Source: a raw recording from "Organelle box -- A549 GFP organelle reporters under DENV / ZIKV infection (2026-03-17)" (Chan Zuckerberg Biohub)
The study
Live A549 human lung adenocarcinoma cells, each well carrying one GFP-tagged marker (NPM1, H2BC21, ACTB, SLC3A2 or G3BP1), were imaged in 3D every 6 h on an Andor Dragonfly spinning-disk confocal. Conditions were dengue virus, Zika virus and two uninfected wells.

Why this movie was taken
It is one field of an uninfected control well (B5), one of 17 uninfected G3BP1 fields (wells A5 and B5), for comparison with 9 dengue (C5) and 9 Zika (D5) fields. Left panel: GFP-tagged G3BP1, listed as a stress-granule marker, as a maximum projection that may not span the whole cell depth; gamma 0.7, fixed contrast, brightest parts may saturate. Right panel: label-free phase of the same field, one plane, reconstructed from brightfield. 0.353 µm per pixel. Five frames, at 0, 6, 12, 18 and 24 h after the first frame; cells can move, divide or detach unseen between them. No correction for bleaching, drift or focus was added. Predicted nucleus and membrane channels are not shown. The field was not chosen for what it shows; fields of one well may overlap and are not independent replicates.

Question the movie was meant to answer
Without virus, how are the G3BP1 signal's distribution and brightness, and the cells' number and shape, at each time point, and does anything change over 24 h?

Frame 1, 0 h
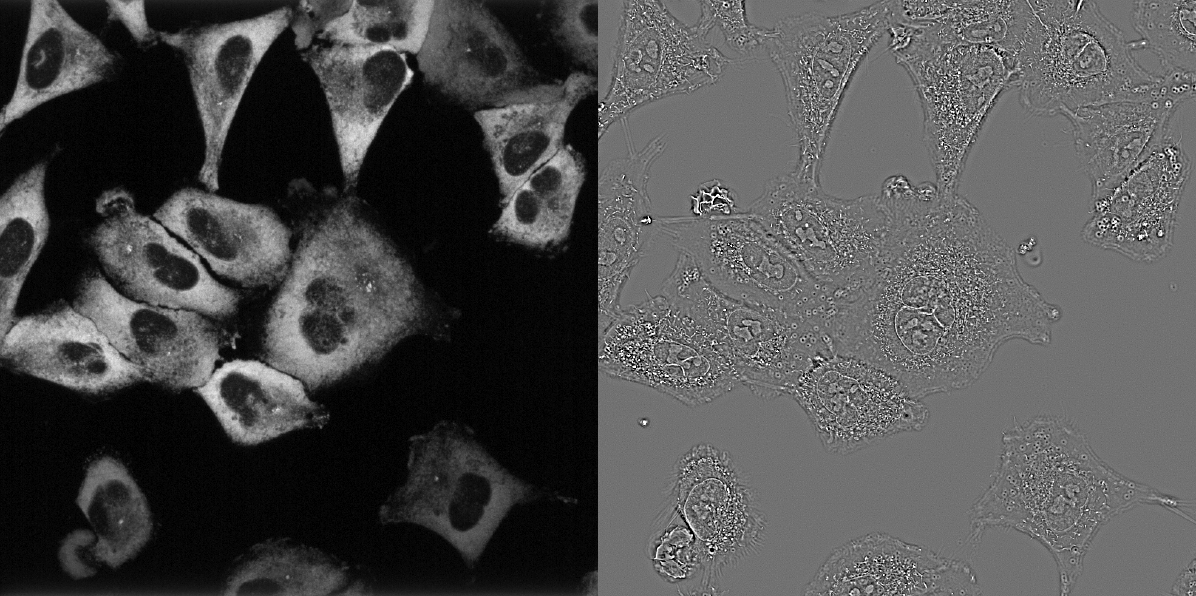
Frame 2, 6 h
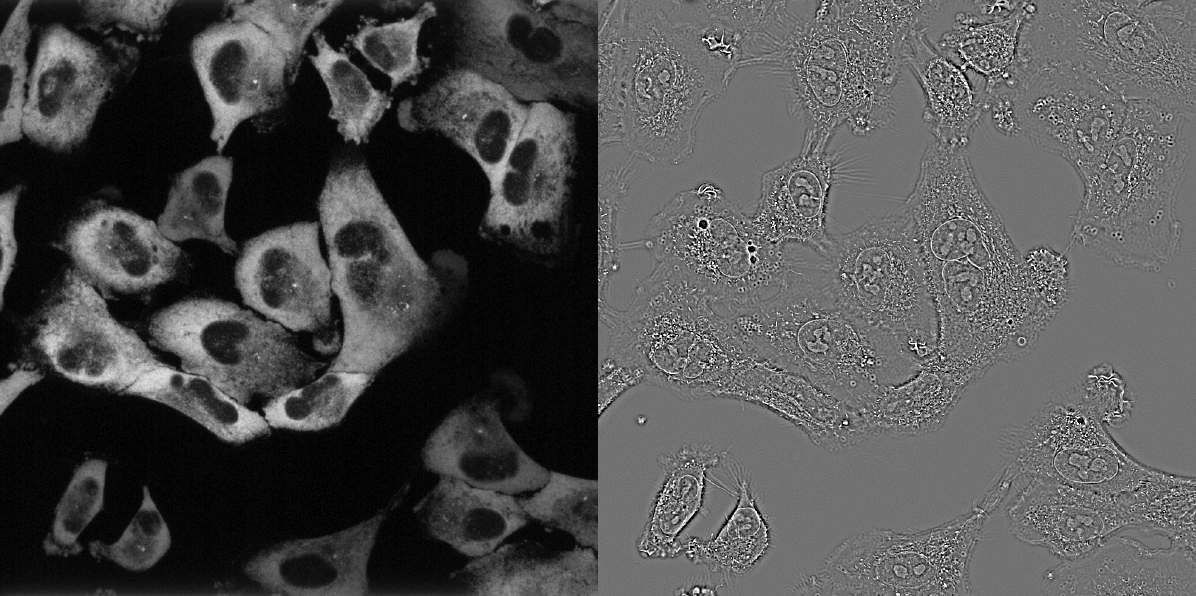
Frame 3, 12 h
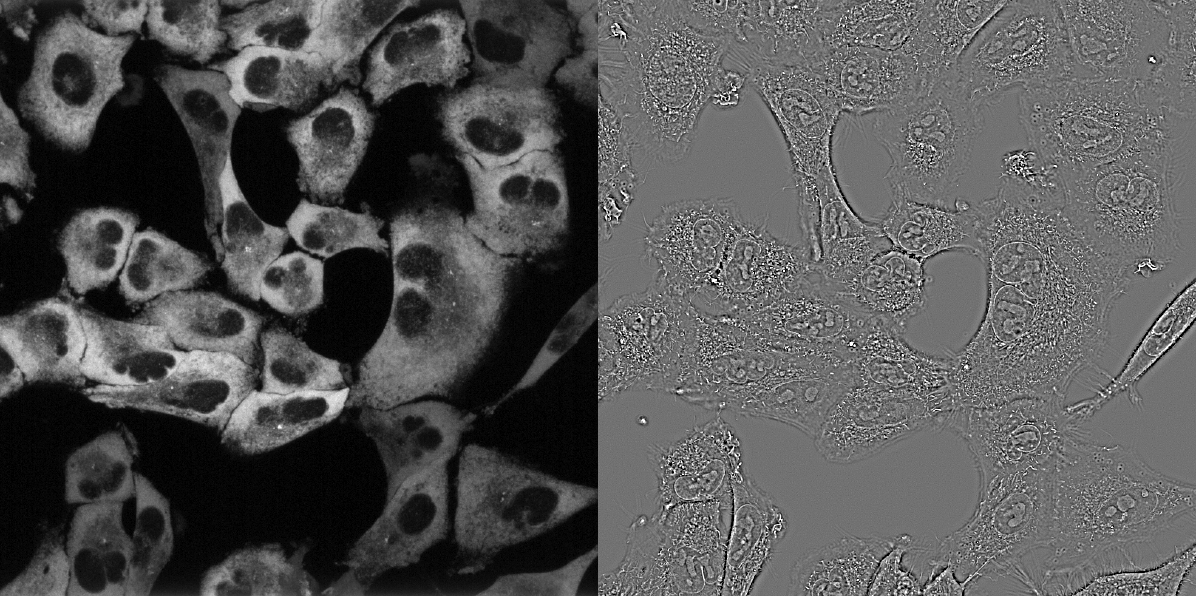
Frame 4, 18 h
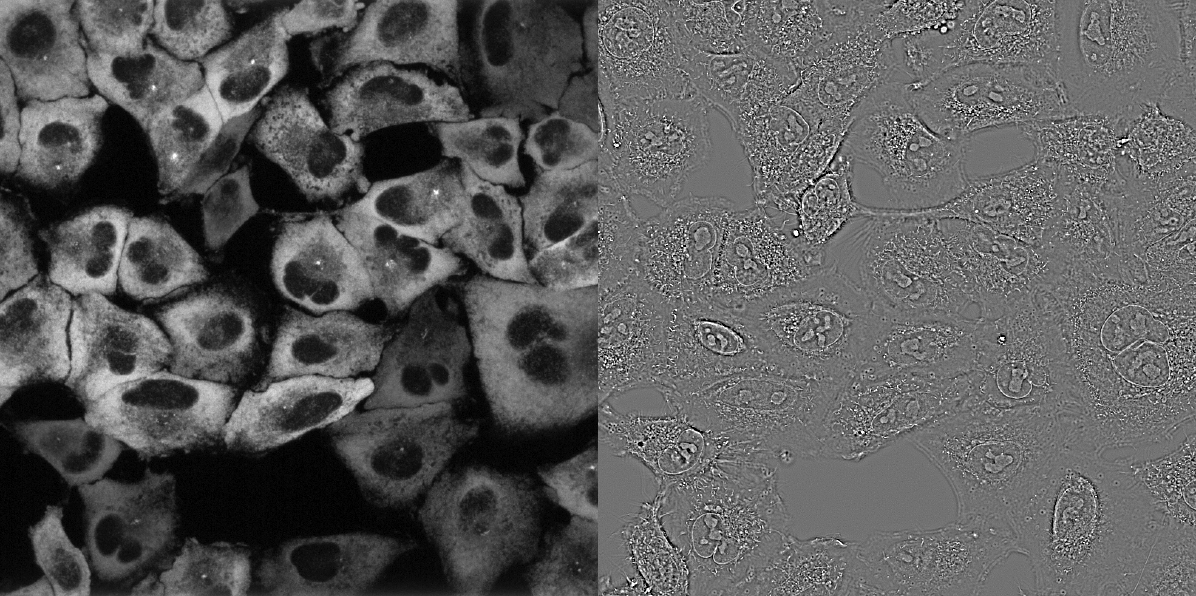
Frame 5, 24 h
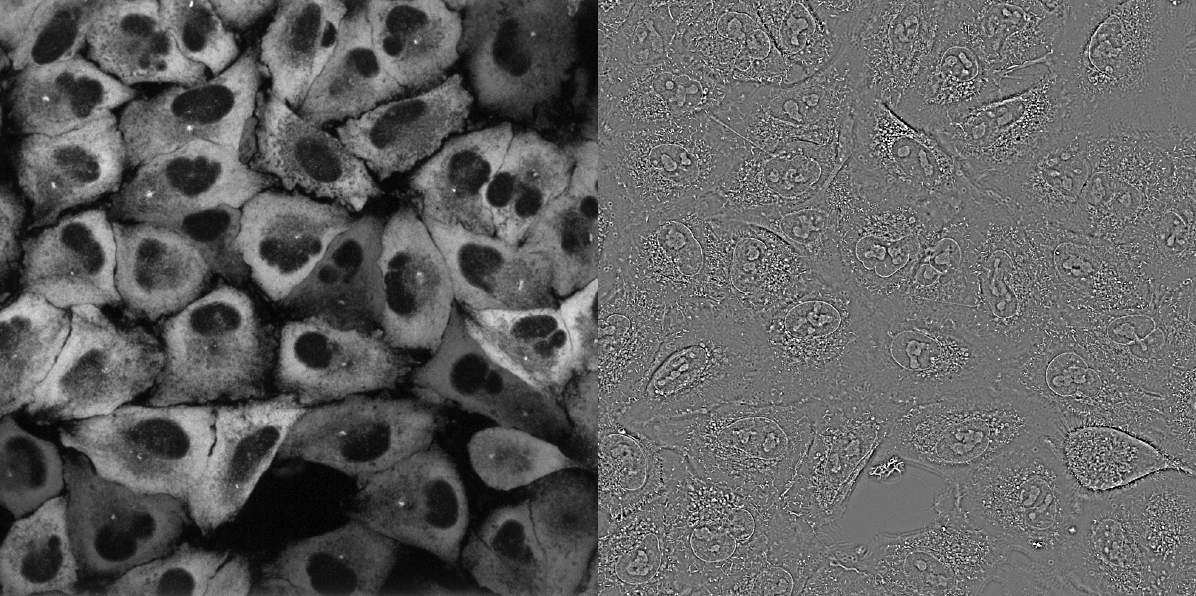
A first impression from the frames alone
One compact G3BP1 speck, or a doublet, per cell becomes conspicuous as the unstressed culture fills in. Frames show tiny specks at 0 h and brighter, mostly juxtanuclear single or double specks at 18 and 24 h, in about half the cells at the end, while the rest of the G3BP1 stays diffuse. Stress granules are known to form as many scattered cytoplasmic foci, so one fixed position per cell suggests a different body: a pericentrosomal aggregate, an aggresome-like deposit of tagged protein, or a small condensate held at the centrosome. The increase over time could reflect culture age, crowding, repeated light exposure or a focus change. It matters for the virus comparison because a spot counter could score these as stress granules.

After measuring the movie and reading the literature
Small G3BP1 speck beside the nucleus, without stress
In uninfected lung cancer cells, 73 of 154 marked cell views carried a detected small bright G3BP1 focus, usually a single speck near the nucleus, and in this movie the share was no higher at 24 h (20 of 42) than at 0 h (9 of 18), so the apparent rise is mostly more cells in view.

What cannot be tested comes first: these movies have no centrosome, Golgi or lysosome marker and no untagged cells, so the identity of the speck is unknown.

G3BP1 is normally diffuse in the cytoplasm and gathers into many scattered stress granules when translation stalls (established knowledge). The first reader saw something else in uninfected A549 cells: one speck or doublet by the nucleus, growing conspicuous as the dish filled. The specks are real and already plain at 0 h. Under a strict rule, 73 of 154 hand-marked cell views carry a focus, and 65 of these have just one; 81 have none. Noise could supply about 17 of the 90 foci.

The time course does not hold in this movie. The share of positive cells is 9/18 at 0 h and 20/42 at 24 h. The median brightness of each cell's brightest focus is 197 and 199 (trend p=0.11). More cells explain most of the impression. Some measurements go the other way: the upper tail is brighter late, pooled foci in four fields brighten from 230 to 295 although contrast does not clearly change, very bright foci rise from 6 h to 24 h, and one field of four rises from 0.45 to 0.67 foci per nucleus. Three of four fall. Texture and saturation do not explain the specks.

Specks repeat in four of four uninfected fields, in both wells. The 150 tested lie a median 4.5 µm from the nuclear edge in a zone 25% dimmer than matched cytoplasm. The 45 Zika-well foci tested show no such zone (0.96), and look scattered and bright. The detector favours dim surroundings, so part of this difference may be selection. The maximum projection may also hide specks, stack two into a doublet or make thin regions dim; it is unlikely to create the specks.

A steady body in the Golgi/centrosome area is my reading, with a centrosomal pool of G3BP1 at about 40%. Lysosomes or lamellar bodies are nearly as likely: some cells show grain clusters, and speck brightness hardly follows expression (rho 0.33). Pericentrin, a lysosome dye, antibody to untagged G3BP1 and untagged A549 would decide.

No paper accompanies the record. The nearest paper opened, PMC8586448, concerns G3BP1 beyond stress granules in lysosomal signalling; no passage I looked for matched. Centrosomal DDX3 is known to me here from its abstract only. The practical point is modest: in this field about half of control cells score a focus, so a spot counter needs an uninfected baseline and a number or position rule.

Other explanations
1. Lysosomes or lamellar bodies near the Golgi, autofluorescent or accumulating GFP (about 35%). For: clusters of grains; dim cells have clear specks, with excess 134 against 199-200 in mid and bright cells, so speck brightness hardly follows expression. Against: excess has a weak link to G3BP1 level (rho 0.33) and most positive cells have one focus. Undecidable without an untagged well. 
2. Small aggregate or aggresome of tagged protein (about 15%). For: juxtanuclear, a brighter tail late. Against: present at 0 h, no rise in median. 
3. Ordinary small stress granules (about 7%). For: no stress-granule component or drug test was made. Against: granules in the infected wells are many, scattered and brighter, and the Zika ones are not in the dim zone. 
4. Noise, saturation or focus (about 3% for the specks as a whole): accounts for about 17 of 90 strict foci, not the rest. 
5. Light exposure or culture age: could cause the weak brightening; not separable, no singly imaged well was available.

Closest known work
Opened: PMC8586448, review of the TSC complex between lysosomes and stress granules, whose abstract gives G3BP1/2 an unexpected role; my search words matched no passage. Same: a G3BP1 role outside stress granules, relevant to the lysosome rival. Different: from what I saw, no single speck per cell. Opened: PMC11185092, GFP knock-in at G3BP1 in a human colon line; no passage matched, so its unstressed cells were not assessed. 
Abstracts only, not opened: PMC5573351, DDX3 RNA helicase at the centrosome throughout the cell cycle in HCT116 and U2OS; same kind of site if ours is centrosomal, different protein and cells. PMC6627235, centriolar-satellite proteome; abstract does not name G3BP1. PMC12216156, G3BP1/2 condensates in beta cells at fasting glucose; metabolic, not one per cell as stated. PMC10830107, G3BP1-dependent condensation of Zika and West Nile RNA; concerns infected cells. 
Left as possibly new: a usually single juxtanuclear G3BP1-GFP focus in about half of unstressed A549 cells. Two opened papers with no matching passage cannot establish novelty.

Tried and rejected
A simple contrast peak count was dominated by texture, with nearly as many negative peaks, and was dropped. Automatic nuclei include gaps and miss dim cells, so main used hand-marked cells; other fields' per-nucleus figures are rougher. A cross-movie run returned nothing and was split. The correlation of speck excess with cytoplasm (rho 0.78) is largely forced by the contrast threshold; 0.33 without it is used. The dim-zone result may be helped by a detector that favours dim surroundings; the Zika foci at 0.96 argue against that as the whole cause, but no surrogate was put through that test. Loss of the single speck in infected cells was suspected by eye but not measured or claimed. Phase crops showed no obvious matching body, but one textured plane makes that negative worthless. 
Projection: GFP is a reduced maximum projection that may miss depth. It could hide specks outside its range, so about half is not a true prevalence; stack specks at different heights into a doublet; and make a thin or organelle-filled region look dim. It is unlikely to create the compact specks.

